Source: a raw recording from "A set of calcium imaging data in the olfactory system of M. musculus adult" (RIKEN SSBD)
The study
The authors use in vivo two-photon GCaMP imaging in adult mice to record sensory neuron cell bodies, their axon terminals in olfactory bulb glomeruli, and mitral/tufted cell dendrites and cell bodies. They compare activity during nasal airflow and during odors at several dilutions.

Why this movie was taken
It is one trial (field posterior3, trial 2) of a series in which the same field was recorded at airflow rates including 50, 100, 200 and 300 (probably mL/min); here the rate is 50. It shows mitral/tufted cell dendrites in glomeruli; the GCaMP variant is not recorded. Both panels show the same 509 x 509 µm field, 1.99 µm per pixel. Left: fluorescence in gray, fixed contrast, lightly smoothed. Right: dF/F against the mean of 0-9 s, blurred by 4 µm: black no change, red +30%, yellow +80%, white +150% or more, blue -25%, cyan -50%. There are 104 frames, 0.429 s apart, 0.0 to 44.2 s of a 45 s recording, as a 3-frame running mean. Airflow times are not recorded; onset near 13 s is only inferred from other sampled trials, and the end is unknown. Motion and bleaching are uncorrected, detector offset is not subtracted, and single sniffs cannot be resolved; fast flicker or banding may be aliasing.

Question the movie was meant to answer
Does fluorescence in mitral/tufted cell dendrites change during nasal airflow at this rate, and if so where, when and in which direction?

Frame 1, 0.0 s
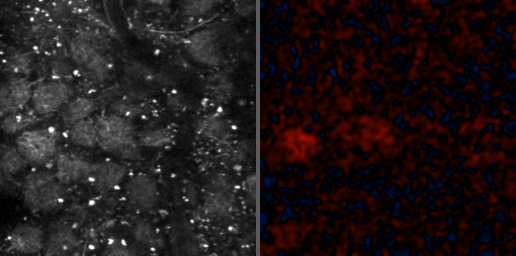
Mitral and tufted cells, the output neurons of the olfactory bulb, fill this field with dendritic tufts. Each tuft normally branches within one glomerulus, where axons of sensory neurons sharing an odorant receptor release glutamate onto it, and local interneurons shape the response. The rounded, faintly textured patches, roughly 50-80 µm across, are glomeruli packed with GCaMP-filled dendrites. Darker gaps separate them, and the branching dark channel is probably a blood vessel shadowing the tissue. The small, intense puncta may be indicator aggregates or autofluorescent granules, so their brightness need not mean activity.

GCaMP reports dendritic calcium, which rises with synaptic input and spikes. In other work, many olfactory sensory neurons also respond to the mechanical force of airflow, so this trial asks whether gentle flow without added odor drives, or through inhibition suppresses, particular glomeruli.

The bulb is now in its presumed pre-flow state, but it is not uniformly quiet. One glomerulus stands about 13% above its own early mean, and a neighbouring cluster about 9%, while most others are within a few percent. This confinement to glomeruli favours ongoing activity, probably driven by breathing, over bleaching alone, although one frame cannot exclude a small shift in focus.

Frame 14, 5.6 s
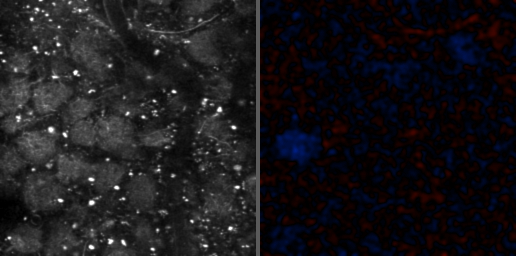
Before the presumed airflow, individual glomeruli are fluctuating on their own schedules. The tuft that began about 13% above its mean fell almost to it by 0.9 s, recovered weakly, then sank about 7% below it from 3.9 s and stays there. A glomerulus beyond the vessel rose about 9% at 0.9 s and faded over the next second or two; it is now slightly below its mean. Another, at the field's opposite edge, was raised by about 6% around 4.7 s and has settled again.

Such staggered, glomerulus-shaped changes fit shared input to sister mitral/tufted dendrites, probably from sensory axons and bursting external tufted cells, better than uniform bleaching or whole-field movement. The dips may be lost excitation or local inhibition; because the reference includes the earlier highs, they need not mean active suppression. Breathing may pace this, but sniff-locked calcium sampled this slowly could alias into slow swings, so my earlier attribution was too firm. The thin process near the vessel changes along its length by only a few percent, possibly a slight focus shift. An airflow response must exceed this baseline variability, which differs between glomeruli.

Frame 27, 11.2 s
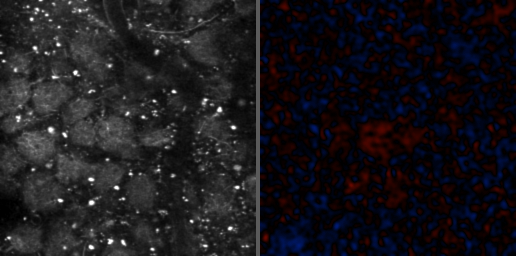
Spontaneous activity continues to move between glomeruli, with no response common to the whole field. The tuft that was below its mean at 5.6 s returned to it by about 7.3 s, stood about 12% above it at 9.0 s, and was back near it by 9.9 s. The dip was therefore reversible, which argues against bleaching. Its dendrites probably regained shared excitation, perhaps through sensory input amplified by external tufted cells; aliased breathing could also produce this slow swing.

As that tuft settled, a central glomerulus and the narrower tuft beside it began to rise, and both are raised by about 4-8% now. Meanwhile the glomerulus in the field's corner sank 6-9% below its mean from 8.2 s and has only partly recovered, so it already has a swinging tonic level before any flow. Lateral inhibition could produce such opposite changes, but their timing alone does not show that these glomeruli are connected.

The central rise precedes the inferred airflow onset and is no larger than earlier swings, so it is probably spontaneous, although the true onset is unknown.

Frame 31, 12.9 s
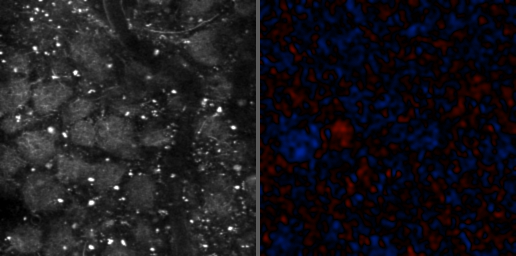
Neighbouring glomeruli are still changing independently as the inferred airflow onset approaches. The central glomerulus and the narrower tuft beside it stayed raised through 11.6 s, then both fell slightly below their means by 12.0 s. The central tuft is now close to its mean again, so its rise was transient, which supports reading it as spontaneous. Because each frame averages three, this may have been one brief burst of shared input, and the abrupt fall need not mean active inhibition.

The tuft that has swung most since the start, on the other side of a smaller glomerulus, began sinking at 11.6 s and has been 7-9% below its mean since 12.0 s. It may have lost tonic excitation or come under periglomerular inhibition. Between the two, the smaller glomerulus was near its mean at 12.4 s and is now raised by about 8%. Opposite shifts in adjacent tufts argue against bleaching or a whole-field focus change. This new rise matches earlier spontaneous swings in size and does not appear at this moment in most other trials of the same field, so it is probably spontaneous.

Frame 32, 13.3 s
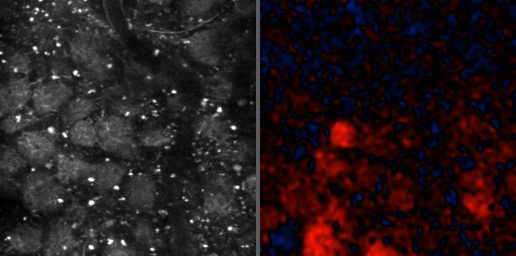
Mitral/tufted dendrites in several separated glomeruli have now gained calcium almost together, the first coordinated activation in this trial. The small glomerulus that was raised at 12.9 s has climbed to about 25% above its mean. Two tufts at the near edge of the field reach about 22% and one across the vessel about 13% within a single frame interval, while the previously depressed neighbour returns close to its mean. The timing fits the inferred onset, and other trials of this field, at several flow rates, become active at the same moment, which makes an unprovoked breath unlikely. Flow probably excites sensory axons, directly by mechanical force or by changing odorant sampling, with external tufted cells amplifying the input. In other work airflow alone activates sensory axons in about half of glomeruli, to differing degrees (PMC13116878).

Tufts in the far half hardly change, either because they respond later or because the line scan had already passed them when input arrived. One corner glomerulus stays slightly low. Weaker increases between active tufts may be out-of-focus dendrites or slight tissue movement, but the sharply bounded glomerular peaks favour neural activity. Frame averaging blurs the exact onset and recruitment order.

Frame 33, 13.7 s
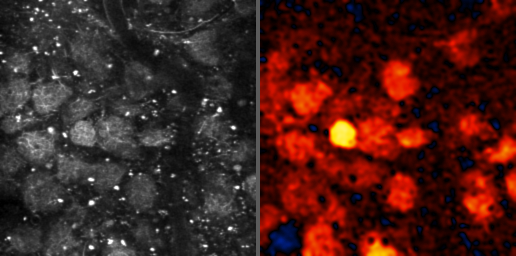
Airflow-like excitation has now spread through most of the field, with mitral/tufted dendrites gaining calcium faster and further than in any earlier spontaneous swing. The small glomerulus jumps from about 25% to nearly 100% above its mean, a tuft at the near edge reaches 55-60%, and many others reach about 20-40%. The formerly depressed neighbour is now about 30% up, and a glomerulus beyond the vessel that had not changed brightens by about 15%. Unequal gains probably reflect receptor-specific sensory input and different local amplification.

Far-half tufts have joined one frame after the near half. Since the laser probably scans lines from far to near, an onset partway through a frame would make the near half appear to respond first, so this is not a travelling recruitment.

The corner glomerulus instead sinks to about 7% below its mean. That is still within its own earlier swings, but its fall while its neighbours rise argues against a uniform brightness artefact and suggests suppression is beginning, probably through periglomerular or short-axon cells, although lost tonic input remains possible.

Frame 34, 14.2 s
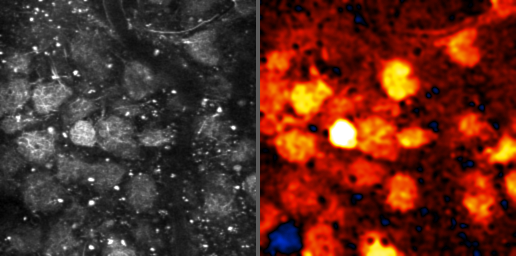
Mitral/tufted excitation is still building, and glomeruli now differ more in how strongly they respond. The small glomerulus passes 150% above its mean, the top of the scale; its fluorescence suggests a peak near 200%. A glomerulus to either side of it in the far half rises from about 35% to roughly 75-80%, and the one beyond the vessel also strengthens. Its larger neighbour gains less, reaching about 50%, with branch-like unevenness that may reflect individual dendrites. Receptor-specific input, local amplification and differing resting fluorescence could all contribute to this ranking.

Several near-half tufts change little, as expected if they rose first because of scan order, though the near-edge tuft climbs to about 90%. The three-frame average would also stretch an abrupt onset over about a second, so this gradual climb need not mean slow recruitment.

The corner glomerulus sinks further, to about 11% below its mean and now beyond its earlier swings, while its neighbours are active. That fits developing local inhibition, though lost tonic input remains possible; in other work inhaling clean air alone can suppress some mitral and tufted cells (PMC6597857). Thin processes between tufts also brighten, probably dendritic calcium or slight movement.

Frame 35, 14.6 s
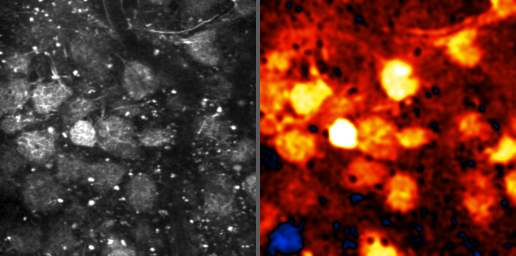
Mitral/tufted responses are now diverging: the strongly driven glomeruli keep gaining calcium while several weak ones already lose it. The far-half glomeruli on either side of the small one strengthen further, and the one nearer the vessel goes from about 80% to nearly 120%. The small glomerulus stays above the top of the scale, where its fluorescence has stopped rising. In the near half, the tuft beside the suppressed corner glomerulus falls from about 30% to under 10%, and a large dim neighbour fades from about 25% to 18%, while the near-edge tuft stays strong.

A brief synchronous burst at onset may have reached many tufts, with only well-driven ones sustaining it. Spreading periglomerular or short-axon inhibition could also cut weak responses short, and the corner glomerulus keeps sinking, to about 14% below its mean, but neither mechanism is shown. Dimming between near-half tufts suggests fading out-of-focus dendrites or slight movement. Frame averaging could still explain the continuing far-half climb, but it would not make a sustained response fall.

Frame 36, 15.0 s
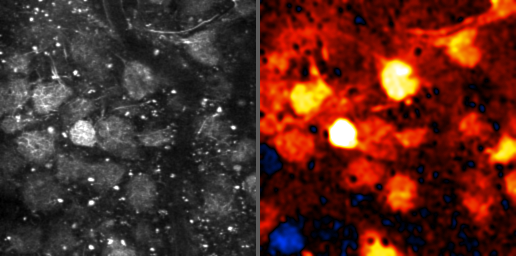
Mitral/tufted activation has mostly stopped building, and the glomeruli are separating into sustained and transient responders. The small glomerulus remains above the top of the scale, although its fluorescence has begun to ease; the tuft nearer the vessel holds near 120%, and its far-half counterpart eases to about 84%. Meanwhile three tufts around the small glomerulus, its larger central neighbour, the narrower tuft beyond and the formerly depressed one, fall together from roughly 55-60% to 30-40%. The large, dim near-half tuft drops to about 7%.

This fits an onset burst that only strongly driven glomeruli sustain, perhaps because periglomerular or short-axon inhibition trims weaker excitation. Proximity to the strongest glomerulus cannot be the whole rule, since another close neighbour stays strong. Fading input between breaths is also possible.

A dim glomerulus at the field's edge now sinks about 5% below its mean, and the corner one is about 16% low, so suppression may be extending to a second glomerulus. Scattered dips between near-half tufts are too small to interpret.

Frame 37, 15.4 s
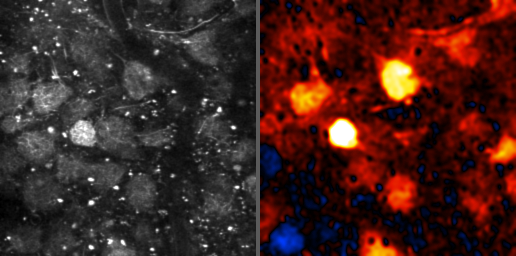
Excitation is now subsiding across most mitral/tufted dendrites, including tufts that had seemed sustained. The far-half counterpart falls from about 84% to 59%, the glomerulus beyond the vessel drops from about 50% to 30%, and the near-edge tuft also weakens. The central glomerulus and the narrower tuft beyond it lose much of their remaining rise, and the formerly depressed one returns to about 10%. My earlier split into sustained and transient responders was therefore too sharp: decay looks graded, with weaker responses disappearing first.

Input probably weakened after the onset burst, through an ebbing breath, sensory adaptation or presynaptic inhibition of sensory axons, while calcium clearance and frame averaging smooth the fall. The tuft nearer the vessel stays above 100%, so drive persists there; the small glomerulus is still off scale, but its fluorescence is falling too.

The corner and edge glomeruli stay low without deepening clearly. Their suppression thus outlasts much of the surrounding excitation, although lost tonic input could also explain it.

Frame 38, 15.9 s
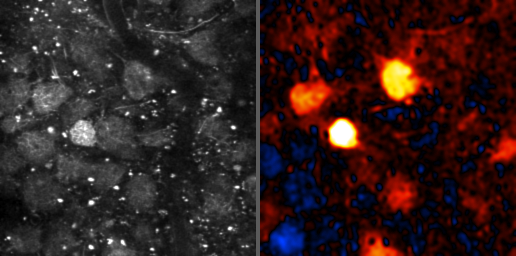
Mitral/tufted excitation keeps draining away, while some weakly driven glomeruli now pass below their starting level. The glomerulus beyond the vessel falls from about 30% to under 10%, a field-edge tuft loses about half its rise, and the far-half counterpart slips to about 46%. Even the tuft nearer the vessel eases, to about 90%. The small glomerulus is just at the top of the scale and still losing fluorescence.

The large, dim near-half tuft, briefly excited at onset, is now about 5% below its mean, beside the persistently low corner glomerulus; the formerly depressed one also dips in part. Calcium clearance alone should return dendrites to baseline, so this rise-then-dip suggests delayed inhibition, perhaps from periglomerular or short-axon cells, or loss of tonic input. The clustering fits a local influence, with the edge glomerulus there also holding about 8% low, although strong lateral inhibition in the bulb is sparse and not simply a matter of distance in other work (PMC6367436). Scattered weak dips elsewhere could reflect bleaching or fading background.

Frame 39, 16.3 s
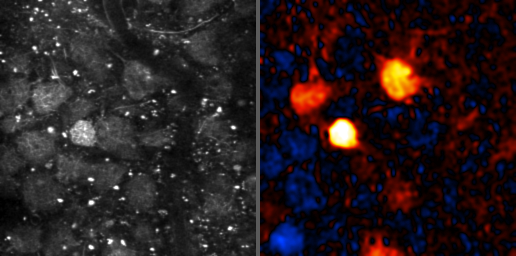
Mitral/tufted excitation is narrowing to a few strongly driven glomeruli while more of their neighbours dip below their starting level. The small glomerulus drops back within the scale over part of its area, continuing its fall. The tuft nearer the vessel eases to about 70%, the far-half counterpart to about 37%, and the near-edge tuft to about 28%. Even the best-driven dendrites are therefore losing calcium, consistent with ebbing input, sensory adaptation or presynaptic inhibition of sensory axons.

The formerly depressed glomerulus is now more uniformly low, by about 7%. The narrower tuft, the one between the small glomerulus and the far-half counterpart, and a far-half edge tuft also dip by 3-5%. My earlier suggestion of clustering near the corner glomerulus was too narrow. Lateral or delayed intraglomerular inhibition could produce these rise-then-dip responses, but each is only at or just beyond its own pre-flow range, and bleaching or slight focus drift could contribute. The corner glomerulus stays about 17% low, holding its suppression while excitation fades.

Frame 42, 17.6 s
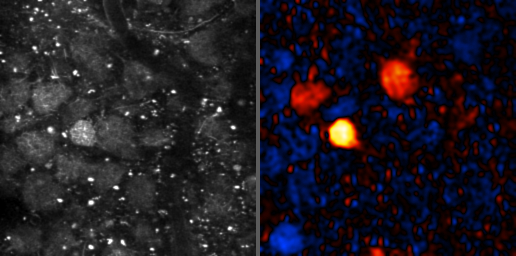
Mitral/tufted excitation continues to decline, but more slowly, leaving calcium concentrated in a few glomeruli. The small glomerulus is now fully within the scale, about 115% above its mean. The tuft nearer the vessel halves, from about 70% to 35%, while the far-half counterpart eases to about 25% by 17.2 s and then nearly levels off. The near-edge tuft shrinks to a remnant. Elevation about four seconds after onset probably reflects residual input as well as slow calcium or indicator decay, though the unrecorded GCaMP variant leaves this open.

The glomerulus between the small one and the far-half counterpart sinks to about 9-10% below its mean from 17.2 s and stays low, fitting local inhibition. The formerly depressed and the large, dim near-half tufts hold 6-7% low without recovering. A faint, patchy dip now extends between tufts and across the vessel, so bleaching or focus drift may explain some of the weak dips. The corner glomerulus, steady at about 18% low, remains the clearest suppression.

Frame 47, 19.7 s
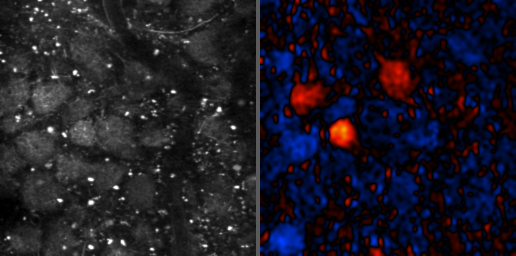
Mitral/tufted excitation is fading at different rates, so glomeruli that responded very unequally are becoming more alike. The small glomerulus loses more than half its remaining rise, from about 115% to 43%, falling fastest before 18.9 s. The tuft nearer the vessel also halves, from 35% to 17%, whereas the far-half counterpart holds at 23-25% until 19.3 s and is still near 18%. Because indicator decay alone should shrink all three roughly in proportion, the plateau suggests weak continuing input there, perhaps from sensory axons that adapt less or from sustained external tufted-cell activity. A similar plateau appears in other trials of this field, so a chance baseline swing is an unlikely cause.

The formerly depressed glomerulus sinks again, to about 13% below its mean by 19.3 s. Its glomerulus-shaped dip exceeds its pre-flow swings and stands out from the patchy background, favouring renewed inhibition or lost tonic input over bleaching alone. The narrower tuft also dips by about 10%, while the glomerulus between the small one and the counterpart does not deepen. The corner glomerulus remains about 17% low, over six seconds after the inferred onset.

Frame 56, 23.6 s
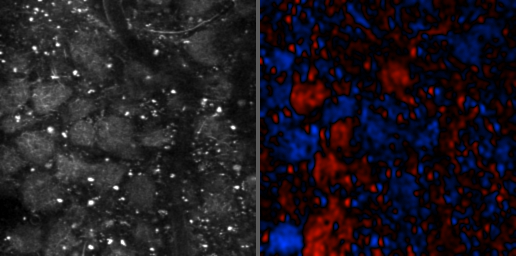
Mitral/tufted activity is shifting: the original airflow responders are nearly spent, while two weakly driven glomeruli become active again. The small glomerulus falls from 43% to about 12% above its mean, and the tuft nearer the vessel from 17% to 10%. The far-half counterpart eases only slightly, to about 13%, so it may still receive weak drive.

Meanwhile the tuft beside the corner glomerulus, briefly excited at onset, starts rising around 21.5-22.3 s and reaches about 13% by 23.6 s. A near-half glomerulus next to the small one stirs from about 22.3 s and reaches about 12%, rising most in the last frame. New excitation or release from local inhibition could drive both; calcium clearance could not. Both rises exceed these tufts' own pre-flow variation of a few percent and recur at this stage in the other trials at this rate, so they are probably tied to the stimulus rather than spontaneous.

The corner glomerulus stays about 17% low as its neighbour climbs, which argues against a shared brightness change. The formerly depressed glomerulus partly recovers, then dips again.

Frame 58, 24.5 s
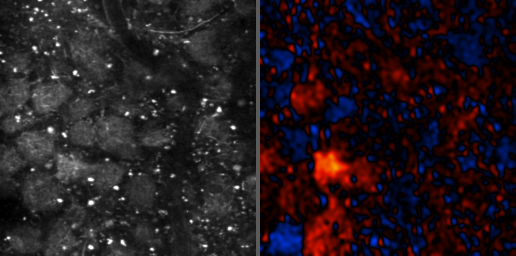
A late burst of excitation is building in one mitral/tufted tuft: the near-half glomerulus beside the small one climbs from about 12% to 44% above its mean, fastest in the last step. That far exceeds any pre-flow swing. Its adjoining, dimmer tuft gains only modestly, to about 11%; a field-edge tuft that had been low since onset joins from 24.0 s, and the one beside the corner glomerulus stays about 16% up.

The same tuft fires at this moment in other trials of the field, and at higher flow rates the sustained responders collapse together just as it starts. Flow therefore probably ends near 23-24 s, making this an off-response: local inhibition may be lifting, or dendrites may be rebounding, with external tufted cells amplifying the burst. Direct sensory firing at offset remains possible. In odor work some mitral/tufted cells likewise respond selectively to decreases in stimulus strength (PMC6397952).

The small glomerulus and the tuft nearer the vessel meanwhile sink close to their means, so the original drive is not returning there. The formerly depressed and central glomeruli recover partly, consistent with inhibition easing or returning input; the corner glomerulus remains about 14% low.

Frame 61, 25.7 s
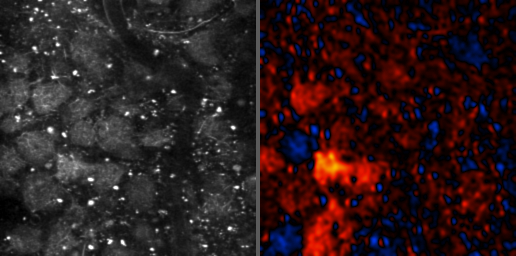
The late excitation is now spreading through neighbouring mitral/tufted dendrites. The near-half burst tuft climbs from about 44% to 55% above its mean at 25.3 s, then eases slightly. Its dimmer adjoining tuft follows, from about 11% to 25%, with most of the gain after 24.9 s. This lag fits staggered input to separate glomeruli or sequential external tufted-cell recruitment. If both tufts belong to one glomerulus, different sister dendrites could explain it.

Suppressed glomeruli recover alongside. The corner glomerulus rises from about 14% to 9% below its mean, the first easing of its long dip; the field-edge tuft reaches nearly 20% above its mean, and the low glomerulus between the small one and the far-half counterpart crosses to slightly above its own. Lifting inhibition or regained tonic input could do this. The counterpart also strengthens to about 22% by 25.3 s. The formerly depressed glomerulus starts to recover but sinks again by 25.7 s, right beside the burst, as local inhibition could produce.

A faint rise now spans much of the field, including gaps between tufts. Weak shared drive, out-of-focus dendrites or a slight focus change could cause it, but not the large glomerular bursts. The recurrence of this late pattern across trials favours an off-response over a breath or spontaneous burst.

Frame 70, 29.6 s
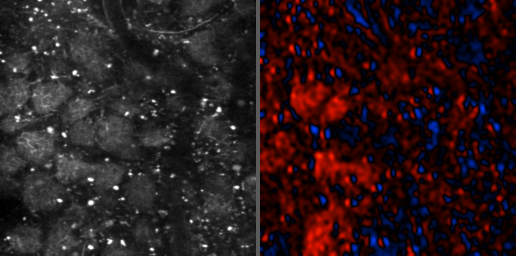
Late excitation is ebbing and shifting between mitral/tufted tufts, while the longest-lasting suppression lifts. The burst tuft falls from about 50% to 20% above its mean; its adjoining tuft peaks near 30% at 26.6 s, then declines to about 15%. Reduced input and calcium clearance could explain both.

The corner glomerulus, low since onset, is still about 7% down at 26.6 s and near its mean from 27.0-27.5 s. The formerly depressed glomerulus recovers alongside it and is raised by 8-9% at 28.7-29.2 s. This reversal argues against bleaching and fits easing inhibition or returning tonic input; since the corner glomerulus recovers around this time in other trials too, the end of airflow probably causes it.

The glomerulus between the small one and the far-half counterpart rises to about 20%, and a far-half edge tuft that had been low overshoots briefly to about 17% at 28.3 s, as rebound from inhibition could produce. The small glomerulus, once the strongest responder, slips slightly below its mean. The narrower tuft rises briefly to about 14% near 26.6-27.0 s while the central one stays near its mean. Rebound and resumed spontaneous activity may overlap in these staggered swings.

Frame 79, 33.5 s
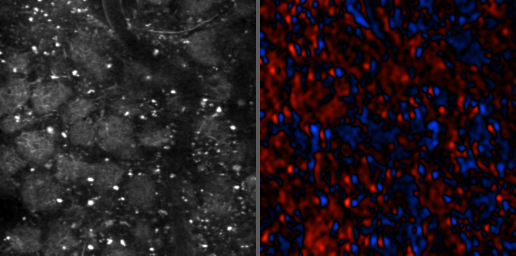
Late mitral/tufted excitation is running down, and most glomeruli settle back within their pre-flow range. The burst tuft and its adjoining tuft hold near 15-20% until about 30.5 s, then fade together to near their means by 33.5 s, probably through waning input and calcium clearance. The tuft beside the corner glomerulus declines more slowly, from about 18% to 10%. The far-half counterpart falls after 30.0 s, while the glomerulus between it and the small one peaks near 24% around 30.5-31.7 s before fading, so the two receive at least partly separate drive.

The corner glomerulus briefly overshoots by 7-9% around 31-32 s and returns to its mean, so its suppression has fully reversed. The formerly depressed glomerulus loses its modest rise, dips about 7% by 30.9 s and is near its mean by 32.2 s, no more than its pre-flow swings and probably spontaneous. By 33.5 s it, the small and the central glomeruli are at most a few percent low, while paired rises and dips around nearby puncta indicate displacement of one to two micrometres, so these weak changes carry little meaning.

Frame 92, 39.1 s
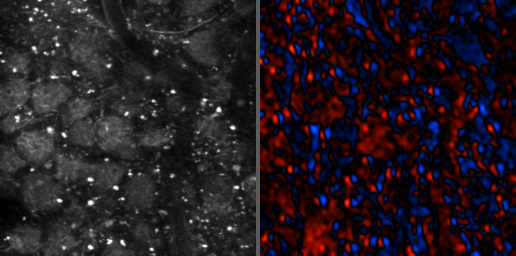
Mitral/tufted dendrites are back to staggered, glomerulus-by-glomerulus activity, with no second coordinated response. The far-half counterpart rises briefly to about 13% above its mean at 34.3 s, then fades as the glomerulus between it and the small one strengthens to about 17% at 35.6 s and holds through 36.5 s. The formerly depressed glomerulus makes two small rises, each about 6%, near 35.2 and 37.3-37.8 s, with a return to or below its mean between them. The central one stays near its mean until 36.0 s, rises about 7% at 36.5-36.9 s, settles, and reaches about 10% by 39.1 s, while the small one dips slightly. Such separate timing and size match the pre-flow swings and fit spontaneous receptor-specific input and external tufted-cell bursts, or aliased breathing; lateral inhibition could explain the opposing pair but is not shown.

A glomerulus beyond the vessel stays about 5% below its mean, through lost tonic input, inhibition, bleaching or the slow displacement, whereas the tuft beside the corner glomerulus remains about 10% raised.

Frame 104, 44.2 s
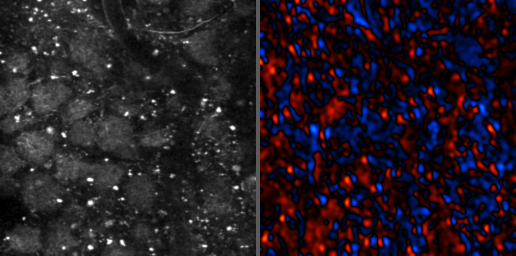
Mitral/tufted dendrites end the trial in staggered local activity, with no second field-wide response. The central glomerulus loses part of its 10% rise by 40.3 s, regains a little, and is slightly low by 44.2 s. The glomerulus between the small one and the far-half counterpart instead strengthens to about 19% at 40.3 s and stays 11-14% raised. The formerly depressed one goes from about 3% low at 39.9 s to 12% up at 41.6 s, then dips by 42.9 s. This brief, tuft-wide swing equals its pre-flow ones and fits a burst of shared input amplified by external tufted cells; aliased breathing remains possible.

The glomerulus beyond the vessel stays low and the tuft beside the corner one stays raised, so slow drift or lasting changes in tonic drive may persist.

Over the trial, the clearest airflow response was the transient, unequal excitation from about 13 s, with sustained suppression in the corner glomerulus and a late burst in one tuft from about 24 s. All three recur at matching times in five other trials of this field at four flow rates, so they are tied to the stimulus, although the flow record itself is missing.

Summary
Mitral and tufted cells send dendritic tufts into glomeruli, where sensory axons sharing a receptor excite them and local interneurons shape the response; GCaMP reports the resulting dendritic calcium. Until about 13 s, individual glomeruli rose and fell on separate schedules, by up to about 13%. Between 12.9 and 14.6 s, tufts across most of the field gained calcium almost together, but unequally: many reached 30-60%, while a small central-field glomerulus passed 150% by 14.2 s. A corner glomerulus instead sank over about two seconds to 17% below its mean. Excitation then narrowed. By 15.9 s the small glomerulus, two far-half tufts and a near-edge tuft were the strongest, and several weak responders had begun to dip below their means. The main response was largely spent by 23.6 s. A near-half tuft weakly driven at onset then rose to 55% by 25.3 s and faded by 33.5 s, while the corner glomerulus began to recover after 24.5 s and reached its mean around 27 s. Staggered, glomerulus-by-glomerulus activity, without a second field-wide response, continued to 44.2 s.

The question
Largely answered. Dendritic fluorescence clearly changes around the inferred onset. It mostly increases, in many separate glomeruli, within about a second (13.3-14.2 s), and is strongest in the small glomerulus and the tuft nearer the vessel. The near half appearing to respond first probably reflects scan order. The frames at 13.7 and 15.9 s show the response best. Decreases also occur: the corner glomerulus passes its earlier swings by 14.2 s and stays about 17% low until about 24 s. The weaker, later dips are less certain because spontaneous swings, bleaching and a drift of about 2 µm overlap them. The onset, the corner suppression and the late burst recur at matching times in five other trials of this field at four flow rates, so they are tied to the stimulus rather than to a chance breath. The flow record itself is missing, but at the two highest rates sustained responders collapse at 23-24 s, suggesting that flow ends then. The movie cannot separate mechanical drive from altered odorant sampling.

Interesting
1. The corner glomerulus stayed low for about 13 s, outlasting most excitation, then recovered. Its dip is deeper at higher flow (about 17% here, 20% at rate 100, 25% at 200-300). This could mean sustained lateral inhibition or lost tonic input. I am confident of the dip, but unsure of the cause. Imaging its sensory axons alongside the dendrites, with and without local GABA-receptor block, would separate these.

2. A weakly driven near-half tuft fired late (24-26 s), followed by its dimmer adjoining tuft, while previously low glomeruli recovered and some overshot. It fires at the same time in all six trials viewed, so it is probably an off-response; whether it comes from release of inhibition, rebound or sensory firing is unknown. Varying flow duration while recording the flow would show whether it follows offset.

3. Responses decayed unequally: from 17.6 to 19.7 s the small glomerulus lost more than half its rise and the tuft nearer the vessel about half, while the far-half counterpart fell only from 22% to 18%. In the higher-rate trials the small glomerulus stays above 100% for most of ten seconds while the counterpart does not gain. Sensory adaptation or local amplification may therefore differ between glomeruli. I am fairly confident of the difference, which recurs across trials, but not of the mechanism. Faster, paired axon and dendrite imaging at several flow rates would test this.

